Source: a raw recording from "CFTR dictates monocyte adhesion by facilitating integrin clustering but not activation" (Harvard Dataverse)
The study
The authors ask how CFTR, the chloride channel mutated in cystic fibrosis, affects monocyte adhesion and the integrins involved. The flow-chamber recordings cover three experiment days, with or without the chemokine CCL2 and with 0, 10 or 50 µM CFTR inhibitor.

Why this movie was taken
It is one of many fields recorded to compare monocyte behaviour under flow between conditions. This field has no inhibitor and no CCL2 (the latter inferred from the folder label). The monocytes' source is not recorded for this assay; other folders use human blood monocytes. The paper describes a chamber coated with P-selectin and ICAM-1. Images are transmitted light with DIC-like relief, with no fluorescence, so integrins cannot be seen. Flow runs right to left (inferred from motion); shear stress and time since flow began are unknown. Dark bands at an image edge appear to be channel walls. The field is 512 x 512 px, about 0.97 µm per pixel (inferred). Every third raw frame is shown: 200 frames, 0.3 s apart, 0 to 59.7 s, without registration or shading correction. 'Rolling' names the assay, not each cell's behaviour.

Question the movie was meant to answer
How do untreated monocytes move along or stay on the coated surface under flow over one minute?

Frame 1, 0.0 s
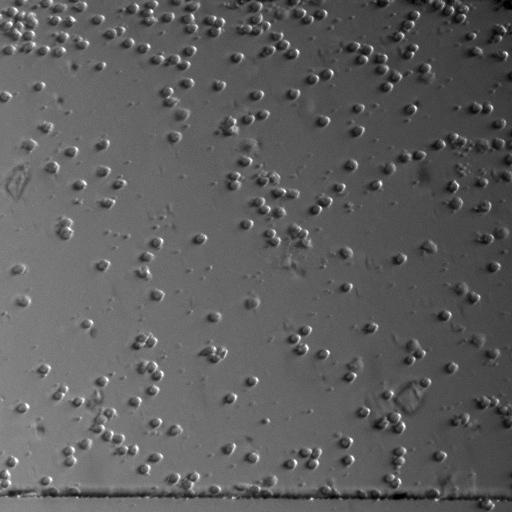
Monocytes have settled on, or are passing over, a floor that imitates inflamed vessel wall. In work on leukocytes generally, PSGL-1 on the cell's microvilli forms fast, short-lived bonds with P-selectin, so that drag turns the cell over as bonds form in front and break behind. Integrins such as LFA-1 and Mac-1 bind ICAM-1; when signalling extends and opens them, rolling slows and the cell arrests, later flattening and crawling. Chemokine normally supplies much of that signal, though in neutrophils P-selectin engagement alone can also activate beta-2 integrins [PMC9692129]. Here neither CCL2 nor CFTR inhibitor is present, so the minute tests how well the cells hold on at baseline, the reference for asking what CFTR contributes to integrin adhesion. In other work, monocytes deficient in CFTR cluster their integrins poorly and adhere less [PMC13685610].

The surface already carries a couple of hundred cells, so accumulation began before recording. Most are round and about 10–12 µm across, with little sign of spreading, which fits rolling, recent capture or arrest without spreading. Many sit in pairs, short chains and clumps, perhaps because captured cells snag others through leukocyte-to-leukocyte contacts, though they may have arrived aggregated. Some clumped cells look rough and granular, possibly activated or damaged, and the small particles between them could be platelets or debris. A few blurred cells probably lie above the focal plane. One frame cannot separate rolling from firm adhesion; displacement over the next seconds will.

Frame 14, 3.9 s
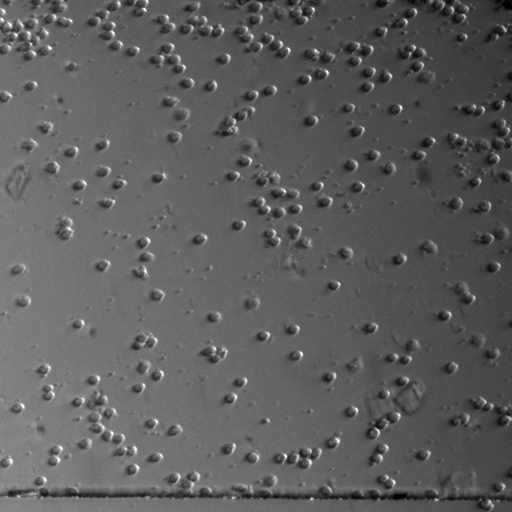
The monocytes are in at least two adhesive states. A little under half travel downstream, mostly at 1–5 µm/s with a few near 7, steadily enough to stay in sharp focus; this fits rolling, with P-selectin bonds forming and breaking under each cell, since freely carried cells would normally move much faster. Slightly more than half do not move at all, many of them close beside rollers in the same flow, so differences between cells or patches of coating, rather than drag alone, probably set who holds. The stationary cells may be using ICAM-1-bound integrins without added CCL2, but four seconds cannot exclude a pause or nonspecific sticking, and they have not spread.

In the central group, one cell of a stacked pair rolls slowly until 3.0 s, then what is probably the same cell appears as a smear for two frames and lies sharply imaged about 60 µm downstream at 3.9 s. This suggests its tethers failed and it was braked, but a single sharp image does not show that new bonds will keep it. Several pairs also separate or change partners, so some clumps noted earlier were passing contacts rather than stable aggregates, while the granular clusters stay fixed.

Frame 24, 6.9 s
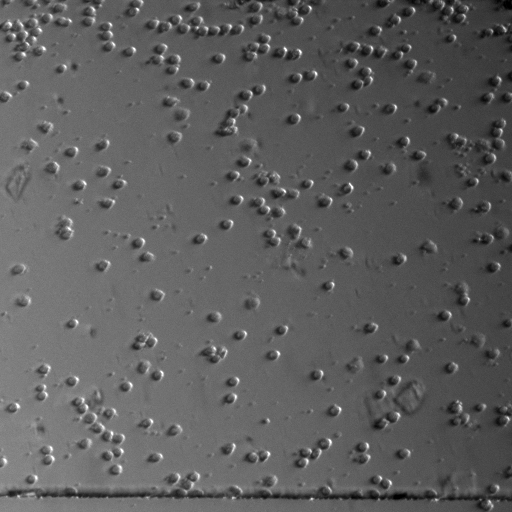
The same two states persist, but rolling now looks jerky: the monocytes slip when bonds fail and slow when new ones hold. Stationary cells, including several beside moving neighbours, have now kept their places for nearly 7 s without visibly spreading, making a momentary pause less likely but not proving integrin arrest. Most rollers make about 2–4 µm/s. Near the wall, one cell just downstream of a cluster creeps at about 3–5 µm/s, jumps about 9 µm between 5.1 and 5.7 s, then stops against a stationary cell within a second. Cell contact, locally slowed flow or fresh P-selectin bonds could each cause this.

Holding can also fail. Beside the crystal-like debris, a cell at the end of a short chain creeps a few micrometres, then is gone by 6.6 s; a slowly passing pair may have dislodged it. Elsewhere rollers close up into strings, probably because the leader moves more slowly. One rough, granular cell next to a pair scarcely moves until 4.2 s, slides about 15 µm trailing a small particle, and is gone by 5.7 s, so the earlier impression that granular clusters stay fixed was too broad.

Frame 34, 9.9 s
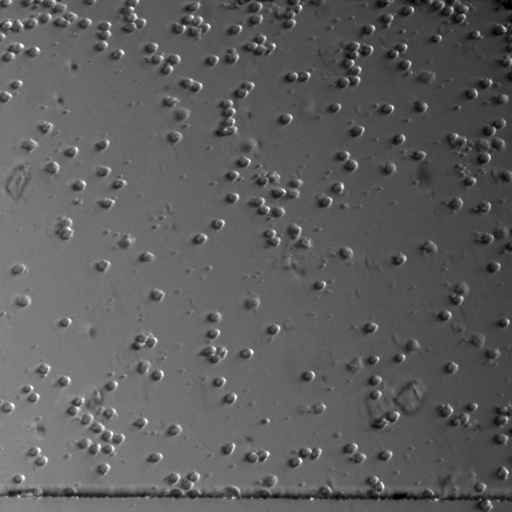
Contact with already adherent monocytes now appears to brake some rollers. In the central area one cell comes downstream at about 8–9 µm/s, spends roughly 1.5 s alongside a stationary cell at about 3 µm/s, then slips past at about 16 µm/s, while its neighbour stays put. Another closes onto the chain anchored by a granular cell and nearly stops, leaving the chain standing across the flow. Brief cell-to-cell tethers, perhaps L-selectin binding PSGL-1 as in other leukocyte assays, could do this; so could simple obstruction or slower flow in the neighbour's wake. Near the upper edge, a line of rollers compacts into a clump, as expected when leaders slow and followers catch up.

Staying still for seconds is not secure arrest: one cell upstream of a stationary neighbour barely moved until 9.3 s, and by 9.9 s only a blurred cell lies about 12 µm downstream, probably the same one losing its bonds. Most stationary cells still hold at 10 s without visible spreading.

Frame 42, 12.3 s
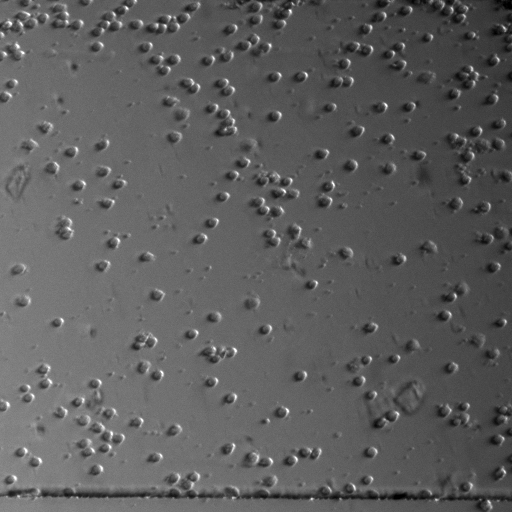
Monocytes are now reaching the surface as groups as well as singly, which favours the earlier alternative that some clumps arrive ready-made. Upstream, an aggregate of several cells and small particles enters as a motion smear at 11.4 s, reaches two slow rollers by 12.0 s, and is sharp but still advancing at 12.3 s. The rear roller now lies against it and the front one has jumped ahead about 10 µm. The collision probably slowed the aggregate while knocking the front roller's bonds loose, though new P-selectin bonds could also brake it.

Cell contacts give way too. The chain across the flow is opening: its uppermost cell has slid about 15 µm downstream while the granular cells anchoring it stay, and the clump near the upper edge has drawn out into a string. In the central area, one of a touching pair rolls off at about 8 µm/s, leaving its partner fixed. Most stationary cells hold past 12 s, still without visible spreading.

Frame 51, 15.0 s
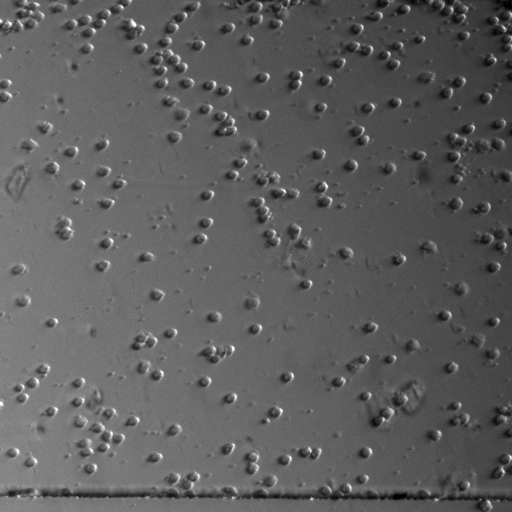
Monocyte adhesion is redistributing through brief bond failure and recapture. In the upper central area, one cell barely moves until 13.2 s, jumps about 18 µm by 13.8 s, then nearly stops against a stationary cell. Nearby, a pair slips together after 13.8 s, then splits: its rear cell slows while the leader goes on to lie beside a slower roller. Recapture next to another cell fits cell-to-cell tethering or local flow shielding, though P-selectin bonds alone could suffice. Farther up, cells passing as a smear at 13.8 s probably swell a three-cell group into a column across the flow.

Contact does not guarantee holding. The aggregate that met two upstream rollers has gone while those rollers creep on, so the braking suggested earlier was at most transient. A roller that had come to rest against the central granular cluster only a few seconds before works around it by 14.7 s and has left it by 15.0 s. In the same instant a rough cell just downstream, in place since 0.0 s, is displaced. One cell, probably one of these two, now lies about 16 µm from that rough cell's old place, against its neighbours. The roller may have knocked it loose, so a long hold is not a permanent one. Many isolated cells still hold without visible spreading.

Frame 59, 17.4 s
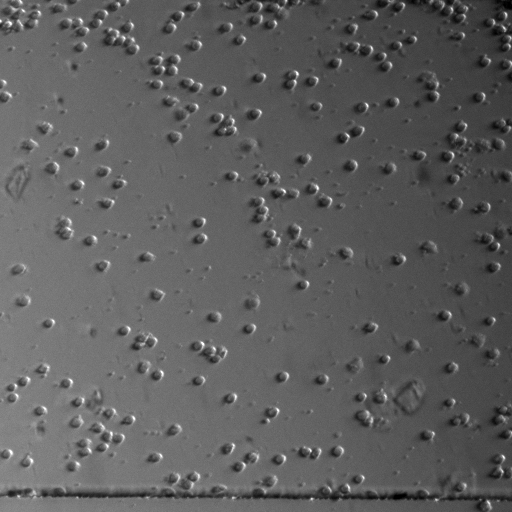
Granular clusters that stay anchored act as brief stopping points that rolling monocytes pass around. At the lower one, a cell that had been touching the upstream side at 15.3 s works around it at roughly 20 µm/s, then slows to about 4 µm/s on the downstream side by 16.5 s. At a neighbouring cluster another roller catches for a fraction of a second before coming free and moving on. The clusters themselves hold, so their grip on the floor outlasts the cell-to-cell contacts. Slowing downstream could mean new bonds, a lingering tether or sheltered flow.

Beside the crystal-like debris, one cell jumps about 10 µm before 15.9 s, then rolls at about 5 µm/s. The nearby pair moves downstream while its cells swap order, with small particles, perhaps cell fragments or platelets, trailing it. A passing aggregate may have struck this group. Many isolated cells still hold beyond 17 s without visible spreading.

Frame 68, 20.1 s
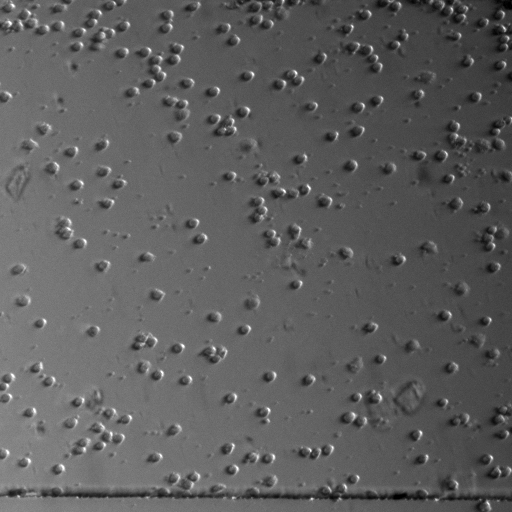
Steady rolling dominates this interval. Three isolated monocytes in the lower half each move at close to 5 µm/s without obvious slips, so the jerkiness noted earlier does not apply to every roller. A constant pace suggests that P-selectin bonds break and are replaced smoothly under each cell. One roller passes a small particle that stays fixed to the floor.

The cell that was just downstream of the lower granular cluster, probably the one that had rounded it, now rolls away at about 7 µm/s. Its speeding up fits a lost tether or leaving sheltered flow, and argues against lasting new bonds there. Near the lower wall, a roller closes onto a stationary pair without dislodging it. Higher up, two monocytes leave a granular cell that itself holds; one probably reappears about 15 µm downstream, and clumps near the upper edge rearrange into looser strings. Many isolated stationary cells hold past 20 s, still without visible spreading.

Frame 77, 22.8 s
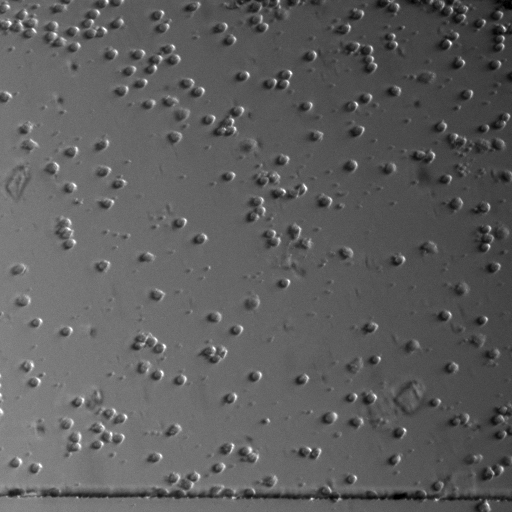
Monocytes close together under the same flow roll at very different speeds, as expected if each is held by a different number of short-lived bonds. In the lower left, an isolated roller keeps up a fairly even 8–10 µm/s, about the pace it had before 20 s, while the next cell downstream creeps at 1–2 µm/s. Fewer P-selectin bonds under the faster cell, or sparser coating along its path, could explain the gap. The faint mark it passes stays put and is probably an out-of-focus spot, not shed membrane.

Anchored groups again collect rollers. The cell that rolled away from the lower granular cluster continues at about 6 µm/s and reaches the next granular cluster downstream, so the same monocyte meets two anchored groups in turn. Another slowly approaches a pair nearby; neither group yields, but whether the arrivals will stay is open.

Contact still gives no lasting hold: the roller that met the stationary pair near the lower wall is gone, while the pair remains. The roller beside the fixed small particle has also vanished, probably detached. Many isolated cells hold past 22 s without visible spreading.

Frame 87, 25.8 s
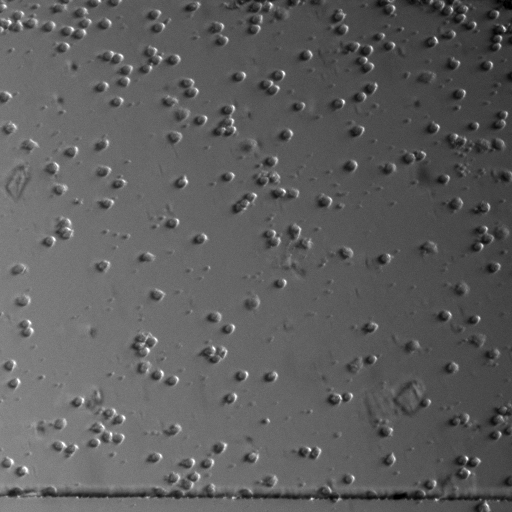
Recapture does not require another cell, which strengthens the case for direct bonds to the floor. In the central area, the upstream cell of a short chain is gone by 23.1 s while its two neighbours hold. In that same frame a smeared cell, probably the same one, is about 105 µm downstream on open surface; by 23.4 s it is sharp, and it slows from about 6 to 1–2 µm/s by 25.8 s. Such a leap within 0.3 s implies almost free transport after its tethers failed, then renewed P-selectin binding, although a newly arriving cell could look the same.

Nearby, a three-cell group swings from across the flow into a slanted file while creeping downstream. Two of its members had barely moved since 0.0 s, so here long-held cells are losing their grip on the floor while keeping it on each other.

The roller that reached the second granular cluster now slides along its side, still touching it, so the contact guides more than arrests it. At lower left, the faster isolated roller catches its slow neighbour and travels as a pair. Many isolated cells still hold past 25 s without visible spreading.

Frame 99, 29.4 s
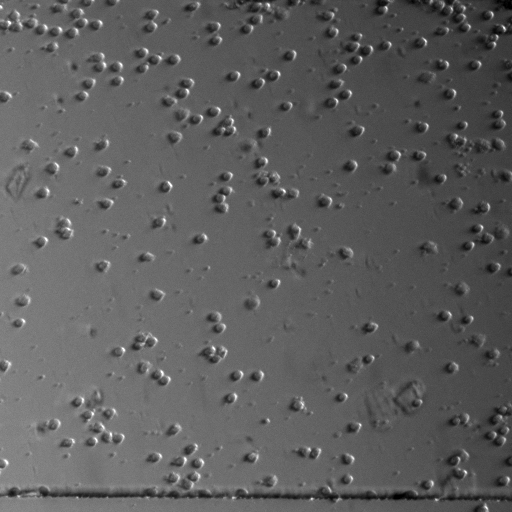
Small groups of monocytes share the drag, so each group's movement reflects the combined hold of its members. The central three-cell group lurches about 7–15 µm in 0.6 s, pivots back across the flow, creeps at roughly 1–2 µm/s until 28.8 s, then starts moving faster. The members at the rear probably lost their floor bonds first and swung around a better-tethered leader. Their contacts outlast several slips, although nothing here identifies the molecules.

Elsewhere cell contacts give way. The cell sliding along the second granular cluster leaves by 28.2 s and rolls on at about 4–5 µm/s, so this cluster too guided it without arresting it. Just downstream of the crystal-like debris, a rough cell bearing small particles parts from its partner after 26.4 s, rolls about 30 µm at 10 µm/s or more, and nearly stops on open surface by 29 s. Its partner only creeps at 1–2 µm/s. In the upper central area, one of three neighbouring cells vanishes within 0.6 s, probably detached.

Many isolated cells still hold past 29 s without visible spreading, consistent with firm adhesion but not proof of integrin use.

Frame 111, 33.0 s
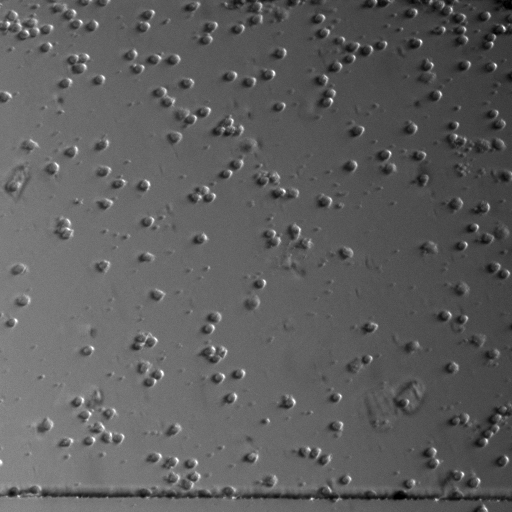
Monocytes in the central three-cell group slip one at a time yet stay together, so cell contacts probably transmit load between unevenly tethered members. Standing across the flow at 29.4 s, the group tilts as one end cell pulls ahead, fastest just before 31.2 s. That cell then slows, and the others close around it into a triangle by 32.4 s. Overall the group advances at about 5 µm/s, without the larger lurches seen earlier.

Anchored cells keep gathering neighbours. Just upstream, a nearly stationary cell jumps about 11 µm by 30.6 s, then creeps onto a fixed trio, making four. Another roller stops against an isolated cell that never moved. Elsewhere rollers slide around fixed partners without dislodging them, so contact brakes some cells but does not capture all.

A different cell, which came onto the crystal-like debris from its upstream edge, is crossing it at about 3–4 µm/s, within the ordinary rolling range, so the debris slows it little if at all. The creeping cell just downstream keeps its slow pace. Many isolated cells still hold past 33 s without visible spreading.

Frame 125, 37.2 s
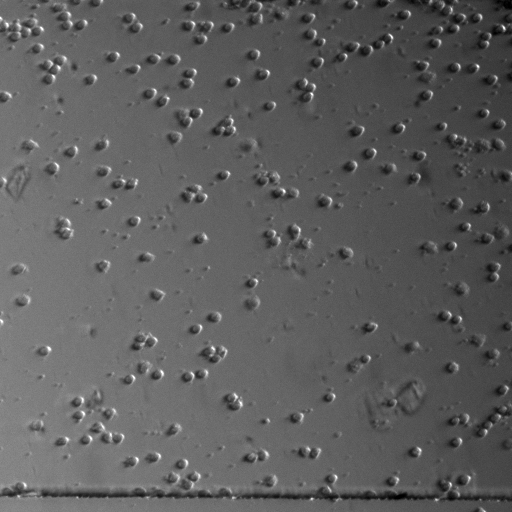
Marginally held monocytes are letting go while their firmly held neighbours stay. Between 34.5 and 35.1 s, the newcomer to the fixed trio vanishes, as does the rear cell of a nearby slow pair. In the lower half, the rough cell that left the debris at 26–29 s has been creeping at about 2 µm/s. Between 34.5 and 34.8 s it leaps about 37 µm to lie against a nearly fixed neighbour, where it stays to 37.2 s. A cell close by also slips about 15 µm. Other rollers keep their usual pace, close to 2 µm/s, through those same moments, so independent bond failures are likelier than a flow surge.

Contact both slows and releases cells. Higher up, a roller brakes from about 14 to 1–3 µm/s on reaching a nearly stationary cell. After 35.7 s, that front cell leaps about 38 µm and stops beside another fixed monocyte, probably through cell-to-cell tethering or local shelter.

The central trio keeps its triangular form but slows to about 2 µm/s. The cell crossing the crystal-like debris slows to about 1–3 µm/s at its downstream edge, then leaves it, so obstruction delays it only briefly. Many isolated cells still hold past 37 s without visible spreading.

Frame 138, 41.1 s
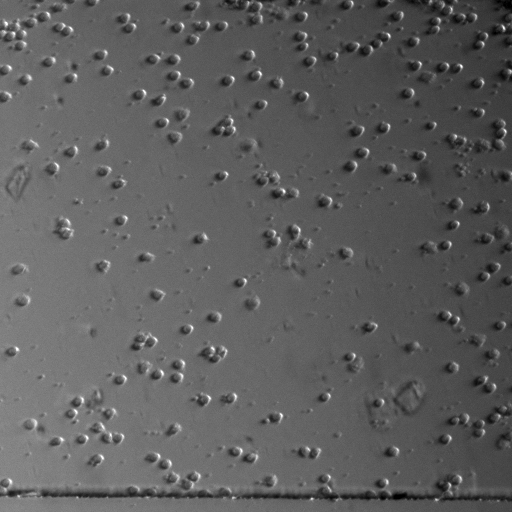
The central trio of monocytes loses its hold on the floor: after creeping little until 38.4 s, all three are gone by 38.7 s, leaving only faint streaks. Shared tethers may delay release, but as each bond fails the load shifts to the rest, so a linked group can let go almost at once. Whether they stayed together in the flow is not visible.

A rough cell just downstream, in place since 0.0 s, is displaced about 18 µm within the same 0.3 s, pauses over a fixed particle, then disappears by 39.9 s. The rear member of a nearby pair goes by 39.3 s, while its partner holds. The shared timing and the streaks leading toward the rough cell make a blow from the departing trio likely, which means even a hold of more than 38 s can be broken; coincident bond failure remains possible. In the lower half, the rough cell that leapt at 34.5 s slides on about 25 µm past its neighbour by 39.0 s and slows again.

Higher up, a monocyte rounds an anchored granular cell by 38.4 s, stops against another cell for about 2 s, and leaves before 41.1 s, again showing contact as a brake rather than lasting capture. Many isolated cells still hold past 41 s without visible spreading.

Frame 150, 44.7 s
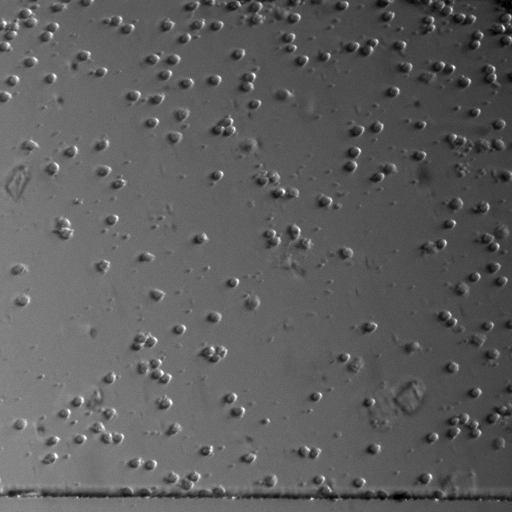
Monocytes here lose their grip in stages and regain it within a second. In the lower left, a rough cell, probably the one that leapt at 34.5 s, barely moves until 42.3 s, covers about 9 µm by 42.9 s and another 25 µm by 43.5 s, then creeps on open surface. One tether failing and overloading the rest would explain the acceleration; new P-selectin bonds probably supplied the brake. Repeated slips by one cell suggest that its hold is chronically weak, or that its rough, particle-bearing surface catches more drag. Its upstream neighbour leaps about 20 µm past a small fixed particle, appears blurred at 42.9 s, and is sharp and slow by 43.5 s beside a stationary cell.

Nearby, two rollers close onto a fixed round cell and its granular partner. One nearly stops alongside; the other blurs at 44.1 s, then settles between the fixed cells. It probably rode up over its neighbour, though rapid motion could also blur it. Neither fixed cell yields, so their floor bonds outlast the collision. Many isolated cells still hold past 44 s without visible spreading.

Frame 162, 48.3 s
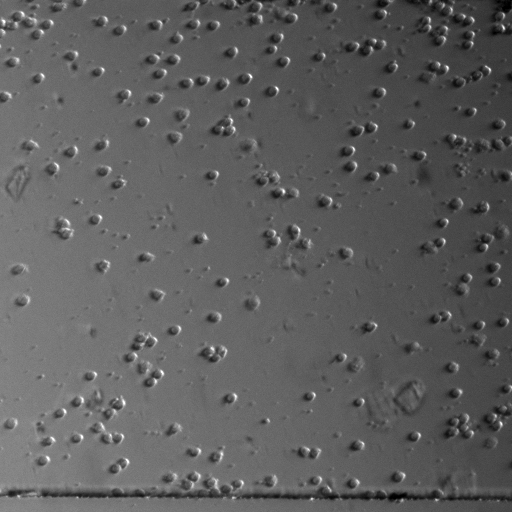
Fixed monocytes brake rollers again, but they do not keep them. At lower left, the two rollers that had closed onto the fixed round cell and its granular partner work past them: one slides around the round cell and creeps on its downstream side. The other passes the granular cell at about 15 µm/s, slightly blurred as if lifted, then slows to about 2 µm/s by about 46.2 s, so its earlier settling was brief.

Detachment is again staged. The same rough monocyte, just below, creeps until 45.9 s, slips about 10 µm by 46.5 s, travels another 30 µm by 47.1 s, then almost stops against a fixed cell. Upstream, one of a pair shifts a few micrometres before vanishing by 48.3 s, while its partner holds. Successive tether loss fits both. Near the lower wall, two rollers meet, blur together and then roll on touching, probably after one rode over the other. Many isolated cells still hold past 48 s without visible spreading.

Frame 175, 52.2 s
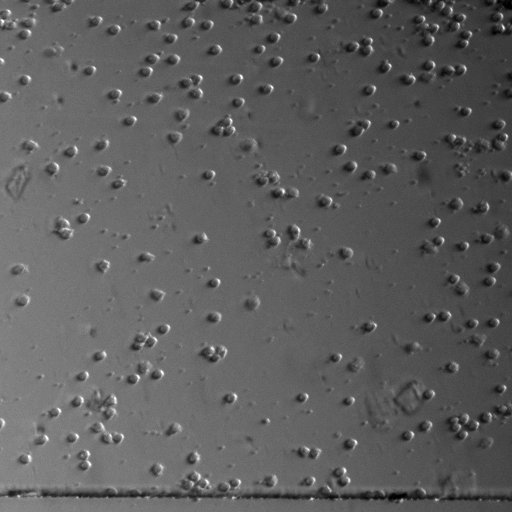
Two touching monocytes near the lower wall, probably the pair that met earlier, now take turns holding. They travel at nearly 20 µm/s until 48.9 s. The rear cell then overtakes while its partner slows, and both almost stop until 51.0 s. The lagging cell next jumps about 12 µm to draw level. Contact probably passes load between unequal floor tethers, although collision alone could cause the swapping.

Between 51.0 and 51.6 s, a cell just past the lower granular cluster also slips about 15 µm and a rough cell about 11 µm. A nearby roller that left its fixed partner keeps its slow pace, so independent bond failure seems likelier than a general surge.

Release is also abrupt: a round cell near the wall is gone by 48.9 s. In the upper central area, two rollers close onto a stationary monocyte, making a trio whose durability is untested. Many isolated cells still hold past 52 s without visible spreading.

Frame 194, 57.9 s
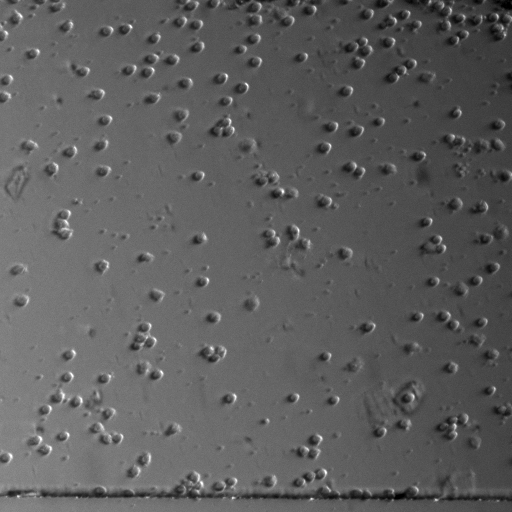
Anchored monocytes are again gathering rollers, although none of these contacts has yet proved lasting. At left, a roller reaches a fixed pair by 56.1 s and is still there at 57.9 s. Another joins the granular trio farther toward the wall, and near the wall a roller advances in slips, then stops against a fixed pair. Cell-to-cell tethers or sheltered flow could brake all three.

Holding fails even after a long stay. The cell whose partner left at about 39 s, and which had itself scarcely moved all movie, slips about 13 µm between 54.6 and 55.2 s, pauses beside a stationary neighbour, and is gone by 57.0 s while that neighbour holds. Of two upper-central trios, one is down to a single cell. A monocyte also slides onto the crystal-like debris and slows to about 1 µm/s, so obstruction or nonspecific sticking can slow cells too.

Many cells still hold past 57 s without visible spreading. Many of them look rough while smooth round cells roll, so damage or nonspecific sticking may contribute alongside integrins.

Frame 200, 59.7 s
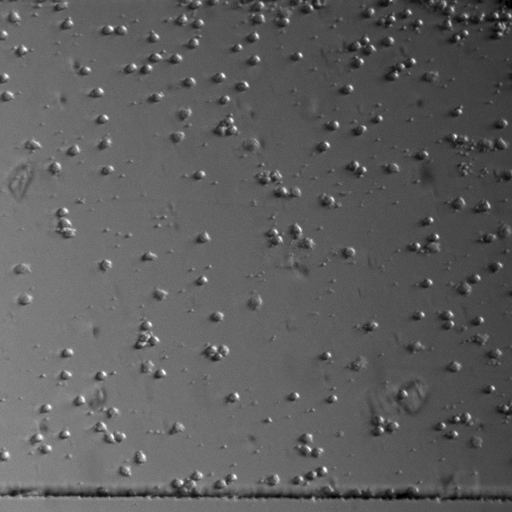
Monocytes finish the minute as they spent it, rolling over and around partners that stay put. At the granular trio, the recently joined roller still touches at 59.7 s, creeping past at only 1–2 µm/s, so this contact has braked it for several seconds without stopping it. The roller that stopped against the pair near the wall now works past it at about 7 µm/s, while the one at the left-hand pair still touches it, creeping around at about 3 µm/s. Below the crystal-like debris, a cell arrives abruptly beside a slow roller by 58.8 s and another rolls up, making a trio that creeps on together. The cell on the debris slips about 5 µm at about 59 s and rolls on. The refocus at about 59 s explains the cells' smaller outlines and extra particles.

Without added CCL2 or inhibitor, many cells hold while others roll on probable P-selectin bonds, slip or detach. Whether integrins secure the holders remains untested.

